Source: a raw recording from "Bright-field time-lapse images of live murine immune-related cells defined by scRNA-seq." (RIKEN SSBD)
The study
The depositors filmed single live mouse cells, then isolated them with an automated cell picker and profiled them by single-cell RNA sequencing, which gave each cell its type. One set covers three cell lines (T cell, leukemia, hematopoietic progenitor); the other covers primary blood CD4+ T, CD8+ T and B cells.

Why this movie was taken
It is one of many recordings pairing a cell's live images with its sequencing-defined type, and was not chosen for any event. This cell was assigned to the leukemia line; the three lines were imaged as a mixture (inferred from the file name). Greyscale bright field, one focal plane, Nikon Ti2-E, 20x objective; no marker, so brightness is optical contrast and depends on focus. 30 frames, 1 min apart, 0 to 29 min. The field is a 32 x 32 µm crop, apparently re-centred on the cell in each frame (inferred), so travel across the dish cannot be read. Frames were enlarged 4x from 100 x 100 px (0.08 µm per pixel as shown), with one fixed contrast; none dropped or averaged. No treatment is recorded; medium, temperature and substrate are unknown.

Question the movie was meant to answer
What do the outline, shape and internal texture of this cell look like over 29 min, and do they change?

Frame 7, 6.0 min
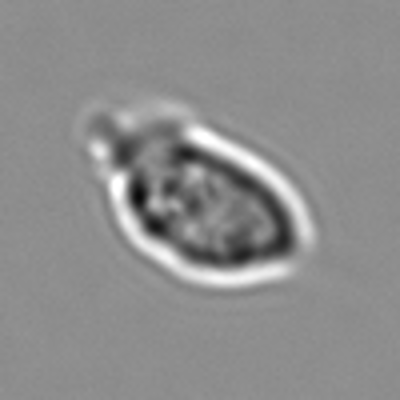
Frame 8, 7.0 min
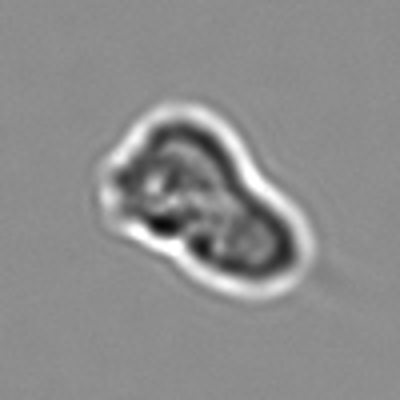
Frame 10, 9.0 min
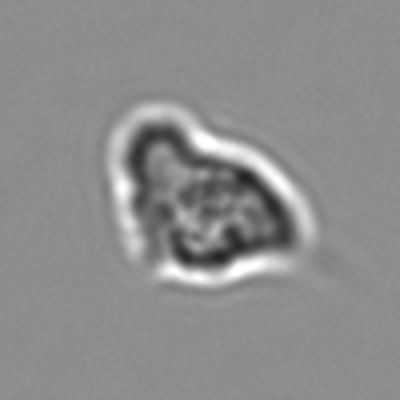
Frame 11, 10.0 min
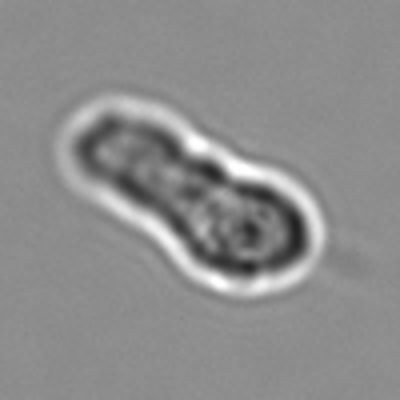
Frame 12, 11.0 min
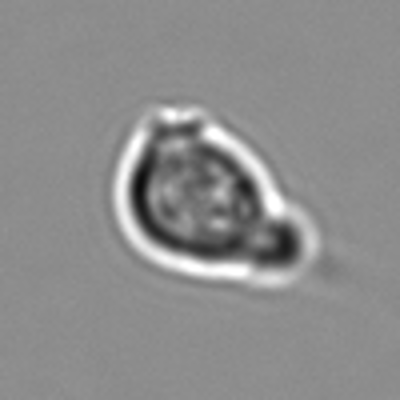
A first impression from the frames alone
Cell axis wanders more after the rear streak disappears. Seen: while the streak is present (6-15 min, not traceable at 8 min), the rear stays at the same side and the elongated outlines at 6, 7, 8, 10 and 15 min share nearly one direction, although the front pushes sideways at 11-14 min. The streak is lost at about 16 min, as the outline smooths and shortens. The axis then turns to nearly upright at 19 min, back through an oblique angle at 21 min, to nearly perpendicular to the 19 min direction at 24-27 min, and tilts the other way at 28 min. The summary's statement that the axis turned only slowly, near the end, overlooks the 17-22 min swing. Inference: a rear tether may hold orientation, and its release may free the cell to turn. The axis was also steady at 0-4 min with no visible streak, which weakens the link.

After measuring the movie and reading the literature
Cell swings more once its trailing thread vanishes
One crawling mouse leukemia cell kept its rear end pointing in a steadier direction while a thin thread trailed behind it than after the thread was lost, but its body axis swung even with the thread present and was steadiest before it appeared, so the movie does not show that the thread held the cell in place.

The decisive tests come first. Cutting the fibre or imaging adhesion cannot be done here. The test that could be run, comparing frames at matched low speed, went against the claim for the main cell: its axis turned no less with the streak than without (20 vs 16 degrees per step, 4 and 9 steps). The axis was also steadiest before any streak appeared.

What is seen: this amoeboid leukemia cell has a thin dark line at its rear in 9 of the 10 frames at 6-15 min, and none visible from 16 min. The later axis turns are real, upright at 19 min and near-horizontal at 24-27 min. Axis spread rises from 13 to 30 degrees after the streak, but the contrast is not secure against all streak-free frames, p=0.10, and the axis swung about 40 degrees and back with the line in view. The rear direction was steadier: 5 degrees with the line and 23 after, though 7 before it.

Background texture lets travel be recovered (27 of 27 closure tests). The cell ran up and left, stalled at about 11-21 min, then ran left. The 19 min swing belongs to the stall, and the later axis follows the new heading. In plate14_73, the one other movie with a clear streak, the line also goes with a long run. Fibre and directed travel are thus confounded, and T cells are known to go straighter when faster (PMC7237209).

Some results resist this account. In the stall, main-cell rear spread was 3 degrees with the line and 20 without, and plate14_73 gave 2 against 15. Slow rear steps in plate14_73 were 3 against 15 degrees, p=0.03, with dependent steps. Travel alone does not predict rear spread. Others resist the anchor: the main-cell slow rear difference is 4 against 8 degrees, p=0.25; one of four measurement settings reverses the result; plate14_73 rear spread in its run with the line (13) matches its stalls without (15); and streak-free cells can hold the rear to 4-5 degrees.

My reading: observation partly confirmed for 1 cell, mainly as a rear-direction effect; the whole-axis tether is not supported. Run-and-stall reorientation is likelier; a rear pivot, seen as a pattern in slow periods of 2 of 2 streak-bearing cells, is untested as a cause. That the line is a retraction fibre is inference. The record mentions none of this, and no source paper was found. I claim nothing for leukemia cells in general. Recovered tracks over the full collection, comparing stalled frames with and without a line, would be the inexpensive next test.

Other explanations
1) Passive anchor of the rear only; about 17%. For: stalled rear SD 3 vs 20 deg in the main cell; 2 vs 15 in plate14_73; slow rear steps 3 vs 15 deg in plate14_73; the line stays aligned on the dish at 11-15 min. Against: main-cell slow rear steps 4 vs 8 deg, p=0.25; rear steady (7 deg) before any streak; plate14_73 rear SD 13 deg in the run with streak, about equal to 15 in its streak-free stalls; rear tip stays within 0.7-1.4 um in those streak-free stalls, against 1.0 um with and 1.7-1.9 um without the streak in the main cell; streak-free plate3_8 has several 5-frame windows of 4-5 deg.
2) Anchor of the whole-cell axis, as first proposed; about 3%. Against: items (a)-(d) of the observation.
3) Reverse causation: turning or backing detaches, slackens or defocuses the fibre; about 10%. For: the cell moved back toward the fibre side at 17-19 min. Against: the line faded at 15 and was gone at 16 min, before that move.
4) Shape-fitting artefact as sole cause; about 5%. For: axis ratio 1.2-1.5 at 13, 14, 19 and 27 min, side protrusions pull the fit, 5 min is a clear case. Against: the turn is also seen in elongated frames (20-26, 28 min).

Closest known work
Nearest: PMC7237209 (opened). T cells in zebrafish go straighter whenever they go faster and turn more when slow. Same: run-and-stall reorientation. Differs: in vivo tracks, not body axis; no fibre. Left as new: only the possible link between a thin rear fibre and steady rear direction in a stalled cell, not established here.
PMC2808253 (opened): T-cell line; after ROCK inhibition a long tail stays attached and usually retracts, after which the cell moves persistently. Same: attached tail. Differs: drug-treated, thicker tail, release does not cause wandering.
PMC8058417 (opened): lymphocyte orientation under flow depends on which end adheres better; cites Valignat 2014 'wind vane uropods' (not opened). Same: an attached end sets orientation. Differs: flow, no fibre.
PMC12887596 (opened): amoeboid Dictyostelium leave retraction fibres; orientation not examined in the passages read.
PMC3808352, PMC9630475 (opened): impaired uropod retraction elongates neutrophils and slows them; no fibre tether in the passages read.

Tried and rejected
Could not be run: fibre cutting, adhesion imaging, focus series, the whole collection. Whole-field line detector caught halos and debris; high-gain sheets washed out; the detector in a check printed nothing and only its picture was used. World mosaic in a check too coarse; the one in a check shows the line clearly only at 11-15 min. Rear-tip search at +/-80 deg reversed the main-cell result. Travel as the sole predictor of rear spread rejected. Raw-data handling: one fixed contrast, no averaging or dropped frames (record), constant background 141 and registration of all frame pairs give no sign of crop rotation or splicing, so these are unlikely to have made the turns. But the single focal plane can hide a fibre that is still there, the 1 min interval misses intermediate motion, the 32 um crop cuts the fibre's far end, and the re-centred crop hides travel, which makes a change of heading look like turning in place.

